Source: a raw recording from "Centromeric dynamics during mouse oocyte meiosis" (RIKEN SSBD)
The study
A collection of confocal time-lapses of mouse oocytes, made to follow SUMO, PIAS ligases, Sgo2 and PP2A at centromeres, and centromeric cohesion, during meiosis.

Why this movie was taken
It is one of several similar recordings of oocytes expressing PP2A-B56-mNeonGreen (green), a fusion reporting where this phosphatase is. H2B-mCherry (magenta) marks chromosomes. No drug or other treatment is stated, nor the mouse strain or which B56 isoform. One panel, 30 µm field, 0.068 µm per pixel. 234 frames, about 4.3 min apart, from 0 to 1002 min; the meiotic stage at time 0 is not recorded. Each frame is a maximum projection of 10 planes 2.7 µm apart, so depth is lost and objects at different heights can overlap. Images are smoothed, gamma 0.8, with one fixed contrast per channel, so a weak channel can show mostly background. Bleaching is uncorrected. Whole-field jumps are probably the microscope re-centring on the chromosomes. Two frames are missing and black. The recording was not chosen for what it shows and may be uneventful.

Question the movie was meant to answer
Where is PP2A-B56 relative to the chromosomes during oocyte meiosis, and does its location or level change over time?

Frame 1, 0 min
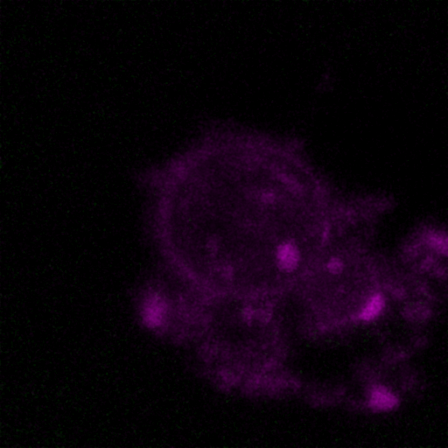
A fully grown mouse oocyte rests in prophase I with its homologues recombined and held together by Rec8 cohesin. When it resumes meiosis, the nuclear envelope breaks down, bivalents condense and align, and separase cleaves arm cohesin so that homologues part. From other work, Sgo2 brings PP2A-B56 to pericentromeres, where it keeps Rec8 dephosphorylated and resistant to separase until meiosis II; B56 also binds BubR1 at kinetochores and helps stabilise microtubule attachments. The movie asks where and when the phosphatase joins the chromosomes.

The oocyte is probably still in prophase I, within its germinal vesicle. H2B-mCherry shows diffuse chromatin rather than compact bivalents: a faint shell encloses a dim sphere about 11 µm across, the size and arrangement expected of a nucleolus wrapped in chromatin, and looser chromatin trails off to one side. The few brighter H2B clumps, on the shell and along the trailing chromatin, are probably chromocentres, where pericentromeric heterochromatin clusters. The nuclear envelope itself is not marked, so the stage rests on chromatin shape; chromosome condensation would test it.

PP2A-B56-mNeonGreen shows no enrichment on chromatin. Its very weak speckle is sparser still in a round zone that overlaps most of the chromatin than in the surrounding cytoplasm, which suggests that the phosphatase is expressed but kept out of the nucleus. The difference is close to the detection limit at this contrast.

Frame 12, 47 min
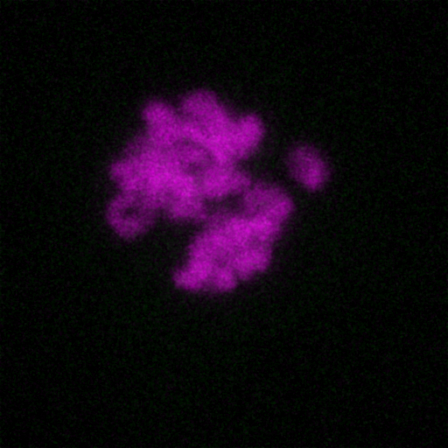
The oocyte resumes meiosis, confirming the prophase I reading. Chromatin keeps its germinal-vesicle arrangement through 17 min. PP2A-B56-mNeonGreen then faintly fills a round zone about 25 µm across at 26 min, a zone that shrinks around the chromatin by 30 min and is barely detectable by 39 min. The likely cause is nuclear envelope breakdown: cytoplasmic phosphatase floods the organelle-poor nuclear space, then evens out as cytoplasm mixes in. This favours nuclear exclusion over lack of expression as the reason for its earlier absence, though the signal is weak.

The nucleolus collapses just as fast: its H2B shell shrinks from about 11 to 7 µm by 30 min and is gone by 39 min, probably because CDK1 phosphorylation dissolves it. H2B-mCherry brightens as chromatin compacts into lobed clumps spanning about 15 µm. One separate body is probably a bivalent, and a small loop may be a ring-shaped one. PP2A-B56 shows no visible enrichment on these chromosomes yet.

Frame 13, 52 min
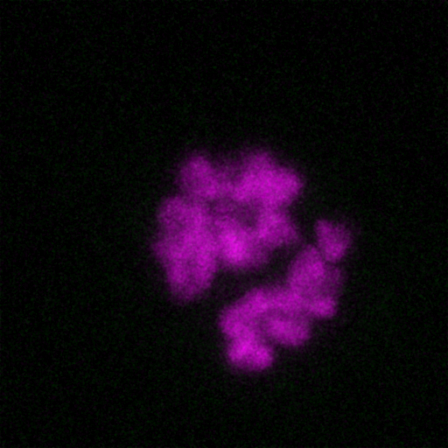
The condensing chromosomes are still being sorted, as expected early in prometaphase I, and are not yet arranged on a plate. H2B-mCherry keeps two main groups, one around a dim centre and one as an arc beside it. The arc now breaks into more distinct lobes, which suggests that bivalents are individualising, although rotation under projection could also expose them. The outlying body, probably a bivalent, has closed a gap of about 1.5 µm and now touches or overlaps the end of the arc. The small loop seen earlier is no longer resolved, so its identity as a ring bivalent remains unproven.

Growing microtubules or cytoplasmic actin could be drawing the chromosomes together; neither is labelled. The roughly 5 µm displacement of the whole set is probably mostly re-centring and says little about transport.

PP2A-B56-mNeonGreen still shows no focus on any chromosome. Either centromeric recruitment has not built up, or it lies below this contrast.

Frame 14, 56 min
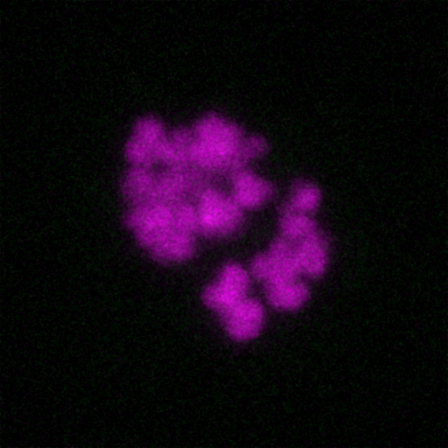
The bivalents continue to individualise without yet congressing. The H2B-mCherry arc, continuous at 52 min, now divides into a two-lobed body about 5 µm long and a larger cluster. Rounded lobes also stand out more clearly at the edge of the main group. The two-lobed body could be one bivalent or two touching ones. Mouse oocytes have 20 bivalents, so several must still overlap in most of these clumps.

Continued condensin-driven compaction probably resolves neighbouring chromosomes, while early spindle microtubules may push or pull them apart. Rotation under projection could open the same gap. The lobes shift by about 1–2 µm relative to one another, so re-centring alone cannot explain the rearrangement. The former outlier stays at the end of the larger cluster, supporting its association with it, though not proving contact in depth. A cleft still separates the two main chromosome groups.

PP2A-B56-mNeonGreen remains undetectable on the chromosomes, so this separation gives no evidence of centromeric recruitment.

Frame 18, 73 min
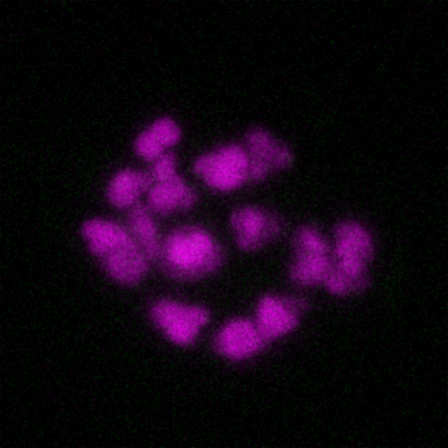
The oocyte disperses its bivalents into mostly separate bodies, probably because the early spindle is forming among them. H2B-mCherry shows the set widening from roughly 15 to 20 µm between 60 and 73 min, as about a dozen bodies resolve and dark gaps open between them. With 20 bivalents expected, some must still overlap. In other mouse oocyte studies, bivalents individualise onto the surface of a growing microtubule ball before gathering into a prometaphase belt. The outward spread, about 45 min after probable envelope breakdown, fits that stage, but no microtubules are labelled and two bodies still project near the centre. Continued compaction narrows bodies but would not by itself carry them apart.

The two-lobed body of 56 min was probably two touching bivalents: one lobe separates, while the other stays beside a lobe from the neighbouring cluster. Homologue separation is unlikely this early.

PP2A-B56-mNeonGreen still forms no detectable foci, even on well-separated chromosomes, so crowding is not hiding strong recruitment.

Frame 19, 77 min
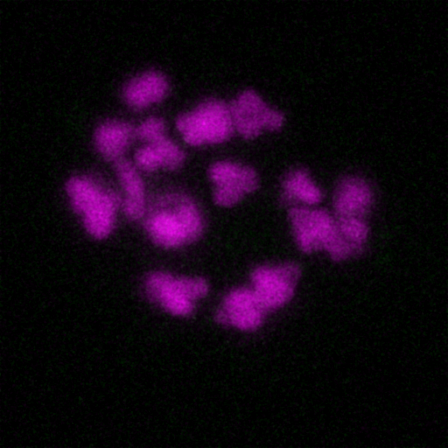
The bivalents keep spreading and separating, probably still pushed outward by a growing prometaphase spindle. H2B-mCherry shows the set widening by about 1.5 µm in both directions, to roughly 21 by 18 µm. The whole set also shifts by 2–3 µm, probably mostly re-centring, but the outermost body at the top moves about 1 µm farther than those at the bottom and breaks contact with its neighbours. That stretch cannot come from re-centring, although rotation under projection could contribute.

About 15 bodies can now be counted, as the cluster on the right divides into three or four. This brings the count closer to the expected 20 bivalents and need not mean that homologues are parting. A chromosome near the centre now shows a three-lobed outline, compatible with a chiasma-linked bivalent seen obliquely, or with two overlapping. No belt or plate has formed.

PP2A-B56-mNeonGreen still shows no focus on any chromosome, so any centromeric pool remains below detection.

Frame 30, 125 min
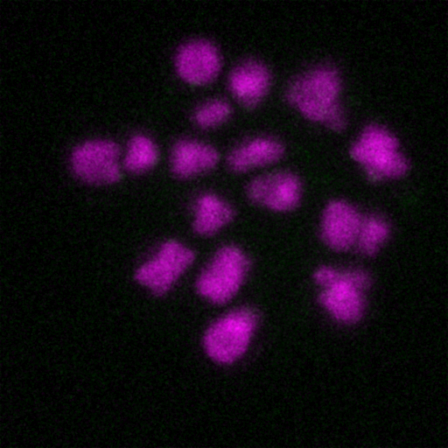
The oocyte finishes individualising its bivalents, and condensation turns them into more compact, smooth-edged bodies, still without a belt or plate. H2B-mCherry resolves about 17 bodies, close to the expected 20, and the set has spread to roughly 23 by 22 µm. At 103–108 min they surround a chromosome-free space that a growing microtubule mass could fill. By 116 min several lie nearer the middle, through rearrangement or rotation under projection. A chain of touching bodies also breaks up then, so attachments or forces probably changed around that time.

Two shapes suggest that homologues remain joined. One body encloses a hole of about 1 µm from 82 to 103 min, as expected of a ring bivalent with two chiasmata, although overlapping chromosomes could mimic it. Another looks cross-shaped at 103 min, fitting a single chiasma.

PP2A-B56-mNeonGreen begins to gather on the bivalents. Small faint foci mark about four of them at 90–99 min, six to eight at 103–108 min and nine of 17 at 125 min, while the gaps between chromosomes stay almost free of foci. The number fluctuates because the signal is weak. At 125 min nearly all lie on the edge facing the centre of the set. Mouse centromeres lie at chromosome ends, so this is probably centromeric recruitment, starting about an hour after envelope breakdown; no centromere marker tests it.

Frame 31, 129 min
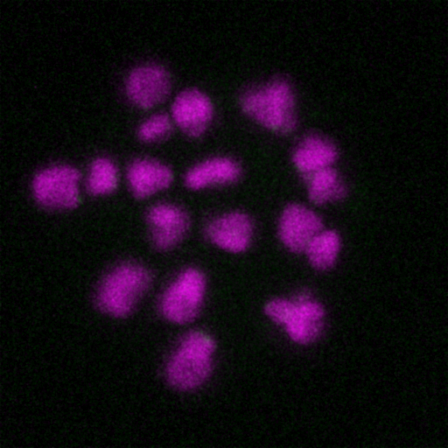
The bivalents are still being moved individually, about 100 min after probable envelope breakdown, and have not gathered into a belt or plate. The set shifts by roughly 3 µm, probably mostly re-centring, but a central bivalent and one on the right move about 1 µm in opposite directions relative to their neighbours. Changing microtubule attachments could do this; rotation under projection is an alternative.

One outer body opens into two lobes about 2 µm apart. They may be two bivalents that had overlapped, raising the count to about 18, or one bivalent stretched about its chiasma. Anaphase is unlikely, since the other bodies keep their outlines.

PP2A-B56-mNeonGreen foci now mark about half of the resolved bodies, 8 of 17, including the leftmost bivalent, which keeps its patch despite the shift, and the lowest, whose focus is the brightest. Those on the outer bivalents all sit on the edge facing the centre of the set, which random noise would not produce. This supports early recruitment to centromeres drawn inward, although the signal is still weak and the other half show none.

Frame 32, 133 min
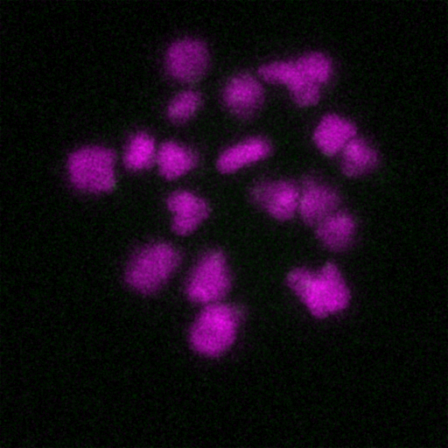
The oocyte is still in early prometaphase I, moving its bivalents individually rather than as a plate. H2B-mCherry shows a shared shift of about 3 µm, probably mostly re-centring, but neighbours also move relative to each other. The central bivalent on the right moves nearly 2 µm closer to the outer pair and now meets it, widening the chromosome-free space below. A bivalent at the top separates from its two neighbours, while the lowest one meets the one above. Shifting microtubule pushes or attachments around a spindle mass could do this; tilt under projection could contribute.

The two-lobed body on the right turns by roughly 30° but keeps its lobes about 2 µm apart, so it is not progressively separating. Two other bodies become more clearly three-lobed, from reorientation or overlapping bivalents.

PP2A-B56-mNeonGreen keeps its faint patch on the same edge of the leftmost bivalent for a third frame, and foci mark about 10 of 18 resolved bodies, most of them facing the centre of the set. The lowest bivalent's patch is weaker. Recruitment is therefore already widespread but faint, and single foci come and go near the detection limit.

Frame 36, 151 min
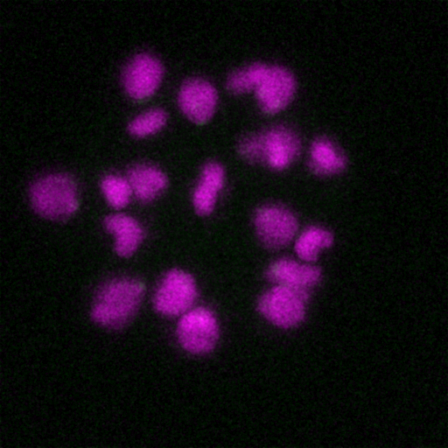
The bivalents complete their individualisation and are probably being arranged over the surface of a microtubule mass. H2B-mCherry now resolves about 19 bodies, or 20 if the remaining lobed one at the top is two overlapping bivalents, matching the expected number. The lower-right three-lobed body resolves into two by 146 min. The right-hand two-lobed body opens to about 3 µm with a clear gap, so it was probably two bivalents, not one stretched.

Motion is individual. A rod-shaped bivalent near the centre turns steadily by about 50°, and the central-right bivalent leaves its neighbours and travels about 5 µm to overlap another by 151 min, enlarging the central chromosome-free space. Changing microtubule attachments probably drive this. The ring could be an early prometaphase belt seen end-on.

PP2A-B56-mNeonGreen keeps its patch on the leftmost bivalent, and foci mark 8 to 15 of the 18–19 resolved bodies from 142 to 151 min. On the outer bivalents they all lie on the side facing the centre. This fits centromeres drawn inward toward a spindle mass while arms trail outward, and because the direction differs around the ring, channel misalignment cannot explain it. The signal is still faint, so the count varies between frames.

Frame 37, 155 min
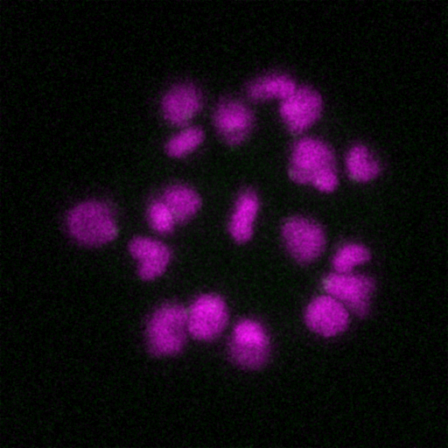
The oocyte now has 20 distinguishable chromosome bodies, the number of bivalents expected, because the lobed H2B-mCherry body at the top resolves into a rounded one and a thinner, elongated one touching it. This supports intact bivalents, though a few bodies still overlap.

After allowing for a shared shift of about 3 µm, probably re-centring, most of the outer chromosomes turn anticlockwise together by a few degrees. The underlying spindle mass, or the whole oocyte, could be rotating, but the turn is small enough to be partly individual movement. The lowest bivalent separates by about 1 µm from its neighbour, which now meets the lower-left one, while two on the left overlap more. Changing microtubule attachments could drive this, although tilt under projection could contribute. No plate forms.

PP2A-B56-mNeonGreen patches travel with the leftmost bivalent, the lower-left one and the inner end of one on the right. Foci mark more than half of the resolved bodies and still lie mostly on the inward side, which argues against random noise and favours recruitment to the centromeres of many bivalents.

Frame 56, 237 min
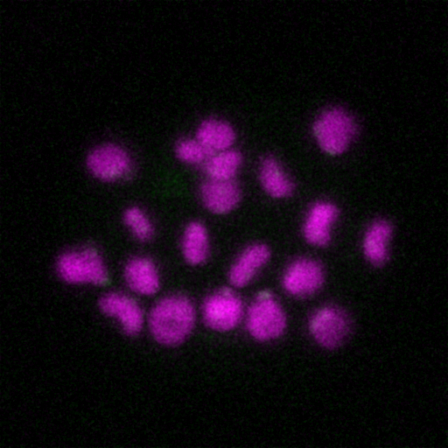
The oocyte remains in prometaphase I, but its bivalents now form a shallower array, possibly a belt viewed obliquely. The set flattens from about 20 to 16 µm, mostly after 198 min, while reaching nearly 23 µm wide. Spindle elongation or tilting could do this. All 20 bodies remain countable, with no sign of anaphase. A lower bivalent shows a dim-centred ring in several frames from 181 to 224 min, as expected for homologues joined by two chiasmata. The central rod turns toward horizontal until 224 min, then partly back, suggesting attachments that are not yet stable.

PP2A-B56-mNeonGreen foci now spread to nearly every bivalent: 15 of about 18 resolved bodies by 181 min, 17 of 18 at 194 min and all by 228 min. They mostly face the centre of the set, clearest on two lower bivalents where patches about 1 µm wide project inward from the H2B outline. This strongly favours centromeric recruitment. The leftmost bivalent becomes angular, its patch at a drawn-out corner, perhaps where microtubules pull the centromere. A broader, more diffuse pool lies in a gap between chromosomes from 194 min to 237 min, possibly at a forming spindle pole; no pole marker tests this.

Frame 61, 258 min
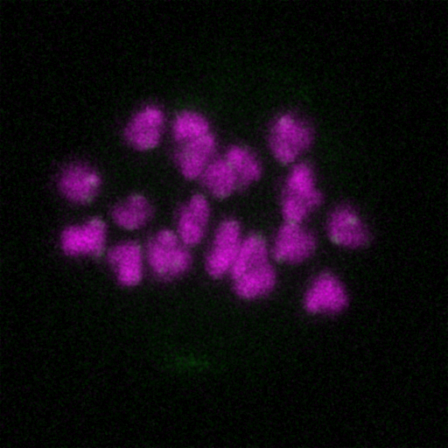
The prometaphase spindle is probably becoming bipolar and elongating. A compact PP2A-B56-mNeonGreen pool lies by the lower edge of the chromosomes at 241 min, persists in every later frame, and ends about 10 µm from the centre of the set instead of 7 µm. A second pool on the opposite side persists too, though it overlaps the outermost chromosomes, and moves from about 5 to 7 µm from the centre. The two thus separate from roughly 11 to 17 µm in under 20 min. This increase is measured between them and relative to the chromosomes, so re-centring cannot explain it, and it strengthens the spindle-pole reading; a tilting axis could contribute.

The bivalents draw into a shallower belt, about 14 instead of 16 µm deep, with more overlap, and no plate. Several, including the central ones, now lie roughly parallel to the presumed pole axis, as stretching or early bi-orientation would produce; tilt remains possible. H2B-mCherry shows no homologue separation. Small PP2A-B56 foci, about 30 in all, sit at many bivalent ends, and the rightmost carries two, perhaps its two homologous centromere regions.

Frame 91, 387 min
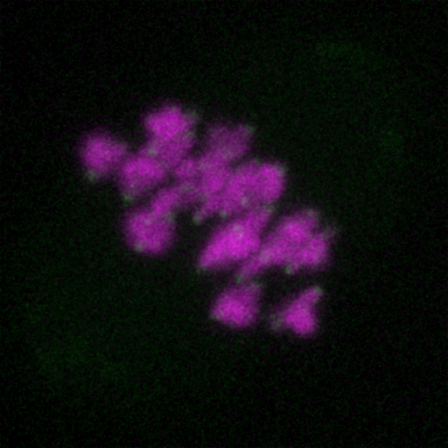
The oocyte bi-orients most of its bivalents and pulls the belt toward a metaphase I plate. From 301 min, H2B-mCherry shows bivalents turning parallel and stretching from about 3.5 to 5 µm, with PP2A-B56-mNeonGreen foci at tips facing opposite sides. Microtubules probably pull homologous centromeres poleward while chiasmata, locked by arm cohesin, resist. The outlying triangular bivalent joins the plate end by 366 min. A rounded one stays displaced toward one pole, perhaps mono-oriented or seen end-on, so alignment is incomplete; no homologues separate.

Diffuse PP2A-B56 pools now flank both faces of the chromosomes, strengthening the spindle-pole reading. Each can be two patches, fitting broad, acentriolar poles. They lie about 21 µm apart at 301 min and 25 µm or more by 344 min, suggesting spindle elongation. The pole axis and plate also turn by roughly 30–40°.

The centromeric foci are clearer, probably through recruitment or end-on exposure. At 387 min, individual rods blur together, more likely from tilt and overlap than from lost tension.

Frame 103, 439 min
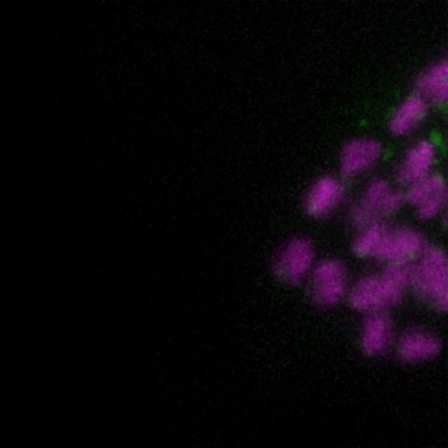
The oocyte enters anaphase I at about 434 min, without first tightening its plate. By 396 min H2B-mCherry again shows stretched parallel rods with PP2A-B56-mNeonGreen at opposite tips, supporting tilt rather than lost tension at 387 min. By 413 min rounded bivalents lie off both faces and the lowest pair stays behind a gap. One carries a focus over its middle, as expected with a centromere facing the viewer, so tilt may explain part of this; unstable attachments are the alternative.

At 430 min the rods are shorter and several bodies look double. One frame later the roughly 20 bivalents are replaced by about 35–40 smaller, slimmer bodies spread evenly through the array. Rotation could not double their number, so homologues have probably come apart, as when separase cleaves arm cohesin, about 6.8 h after envelope breakdown. PP2A-B56 foci still sit on these newly freed dyads at 434 min, which is where and when protection of pericentromeric cohesin would be needed.

At 439 min part of the separating array has left the field: about 15 compact bodies remain, and bright PP2A-B56 puncta appear beyond them, in what is probably the opening gap between the two sets.

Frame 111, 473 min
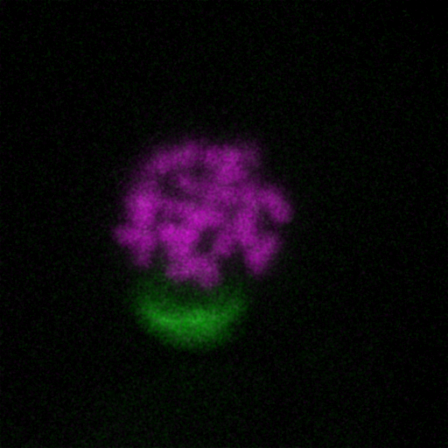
The oocyte carries its separated homologues apart in anaphase I. By 443–452 min, H2B-mCherry shows two groups of short, compact chromosomes moving apart. Together they exceed the 20 bivalents, as expected once separase cuts arm cohesin and releases the homologues as dyads.

PP2A-B56-mNeonGreen fills the gap as many puncta of about 1 µm, probably on overlapping microtubule bundles of the central spindle; in other cells PP2A-B56 bound to the kinesin KIF4A acts there (PMC7108865). This zone narrows from roughly 15 to 9–10 µm by 460 min as the puncta merge, then appears as a 7–8 µm cup by 473 min, fitting a cleavage furrow squeezing the midzone toward a midbody. No membrane or microtubule marker confirms this.

One group gathers into a disc about 12 µm across. The midzone switches sides of it between 460 and 469 min; similar lobes suggest the same set with a tilting axis, though re-centring on its sister is possible.

The chromosomes lose most of their PP2A-B56. By 464–473 min its signal on them, relative to H2B-mCherry, is about half that before anaphase, and foci are about four times fainter. The H2B lobes stay sharp, so clumping alone does not explain it. The phosphatase has probably left centromeres or moved to the midzone; a pool below this contrast could remain.

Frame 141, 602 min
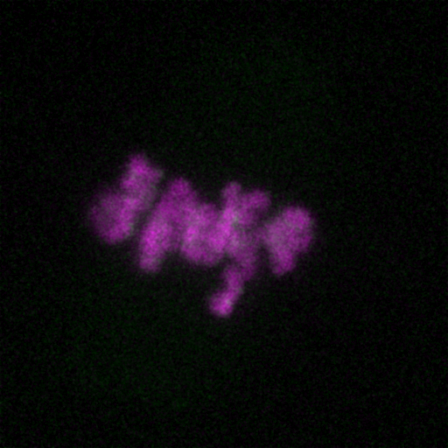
The oocyte exits meiosis I and builds a meiosis II array without re-forming a nucleus: H2B-mCherry stays condensed throughout. The compact disc loosens by 495 min and spreads over more than 25 µm by 516–525 min as separate dyads, some V- or X-shaped, as expected for sisters joined mainly near their centromeres. A new spindle probably then gathers them: they converge by 559 min and form a plate about 15 µm long by 581 min. In other mouse oocytes, anaphase I to the metaphase II plate takes a similar 2.5 h or so (PMC6680117). This suggests the tracked set belongs to the oocyte rather than the polar body. At 602 min one elongated chromosome still projects from the plate, so alignment is incomplete.

PP2A-B56-mNeonGreen brightens sharply in the presumed midbody, which becomes a bright-rimmed body about 8–9 µm long, supporting the midzone reading. The chromosomes later lie farther from it, until it leaves the field.

The phosphatase also returns to the chromosomes. Faint puncta lie over them at 482–503 min, and their signal relative to H2B, lowest near 495 min, about doubles by 563 min and nearly triples by 589 min. This suggests renewed recruitment as meiosis II begins; overlap obscures individual centromeres. Weak haze on both sides may mark meiosis II poles.

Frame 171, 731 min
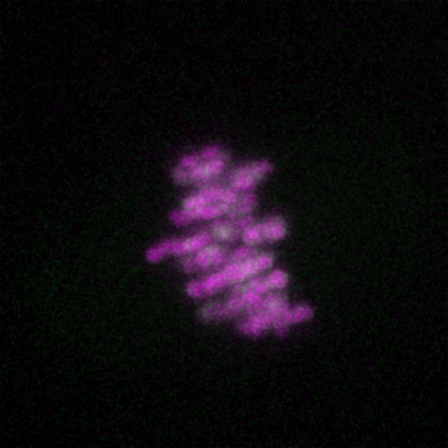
The oocyte forms a metaphase II plate and holds its sisters together. The elongated chromosome lies about 2 µm clear of the plate at 624 min, touches it again by 632 min and is no longer distinct at 667 min, so it probably gained working attachments and congressed. The plate then turns by roughly 45–50°, mostly after 667 min. It looks broad at 710 min, when nearly 20 rods separate, and narrows again by 731 min. That reversal, with rods still parallel and close to the 20 dyads expected, fits spindle tilting rather than anaphase II.

PP2A-B56-mNeonGreen keeps accumulating on the chromosomes and now exceeds its metaphase I level relative to H2B. It spreads along whole rods, including projecting arms, with brighter patches near the middle of many, whereas in meiosis I it was concentrated at bivalent tips. Sister centromeres pulled toward opposite poles, with arms trailing outward, would put the patches there. Dim cytoplasm and the much lower signal over equally H2B-bright chromosomes earlier argue against bleed-through. This supports a chromosomal pool rebuilt after anaphase I, part of it probably pericentromeric, though whether it protects cohesin is not tested. Very faint haze still flanks the turned plate, probably at the poles.

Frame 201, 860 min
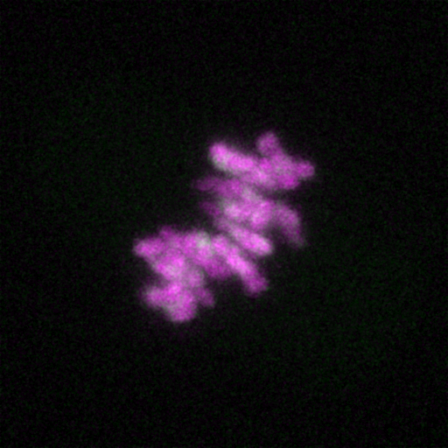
The oocyte remains at metaphase II: H2B-mCherry shows no separation into two sister sets over more than two hours. In other mouse eggs, Emi2 restrains the APC/C to maintain this arrest, but it is not tested here. Chromosomes still leave the plate. One body, about 3 µm wide and probably a dyad, lies roughly 5 µm from the plate's middle at 774 min but is no longer separate by 796 min. Others project sideways, and the plate is tightest at 817 min before becoming stepped by 839–860 min. Attachment loss and correction could cause this, though tilt and bending of the plate may contribute.

The plate turns by about 60° overall, probably with its spindle or the whole oocyte.

PP2A-B56-mNeonGreen stays on the chromosomes, including the displaced one, so its binding probably does not require alignment. It covers whole rods with brighter patches. The patches look uneven at 860 min, but the phosphatase is not lost: its signal on chromosomes rises by about a third over the interval and grows slightly even relative to H2B-mCherry, which also brightens. Continued synthesis of the tagged proteins probably outpaces bleaching.

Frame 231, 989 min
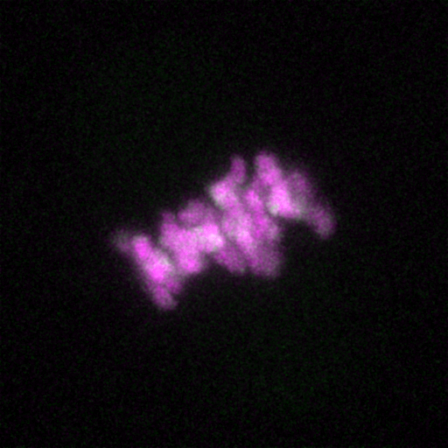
The oocyte holds its metaphase II arrest, about 400 min after the plate first formed, with no H2B-mCherry separation into two sister sets. The plate keeps changing shape. The stepped plate of 860 min straightens by 882 min, then one chromosome lies 5–6 µm off its midline at 925 min, while another hooks out on the opposite face. Neither is distinct at 946 min, and the plate is compact by 968 min but ragged again by 989 min. Chromosomes may lose and regain balanced kinetochore pulling. However, in other mouse eggs tracked in 3D, attachments and positions are stable through metaphase II (PMC6680117), so tilt exposing projecting arms is a serious alternative.

The plate turns by roughly 20° overall, probably with its spindle or the whole oocyte.

PP2A-B56-mNeonGreen remains along many chromosomes, including the displaced one, with brighter patches. Its signal on the chromosomes climbs only a little more, nearly in step with H2B-mCherry, so it approaches a plateau. A chromosomal pool therefore persists through the arrest at roughly twice its metaphase I level relative to H2B. Overlap hides how much of it is centromeric, and the movie does not test whether it protects cohesin.

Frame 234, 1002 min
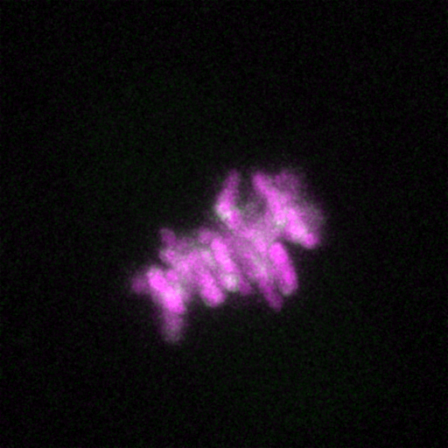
The oocyte is still arrested in metaphase II as the recording ends, with its plate being adjusted rather than split. H2B-mCherry resolves parallel rods more clearly by 998–1002 min, but they remain in one array about 14 µm long with no second set, so sister cohesion still holds. The dyad projecting from the right end of the plate is a distinct body through 998 min and overlaps its neighbours at 1002 min. Kinetochore pulling may have drawn it in, but four minutes and possible tilt leave this open.

PP2A-B56-mNeonGreen stays on the bend of a dyad protruding from the upper face in all four frames, 2–3 µm off the midline. That supports centromeric binding without full alignment.

Across the movie, the phosphatase is kept out of the prophase nucleus, gathers as foci on bivalents from about 90 min, marks their ends through meiosis I, moves mainly to the presumed midzone at anaphase, then returns to cover the meiosis II chromosomes with brighter patches. Its signal on chromosomes rises in each division and roughly halves at anaphase I. Whether it protects cohesin is not tested.

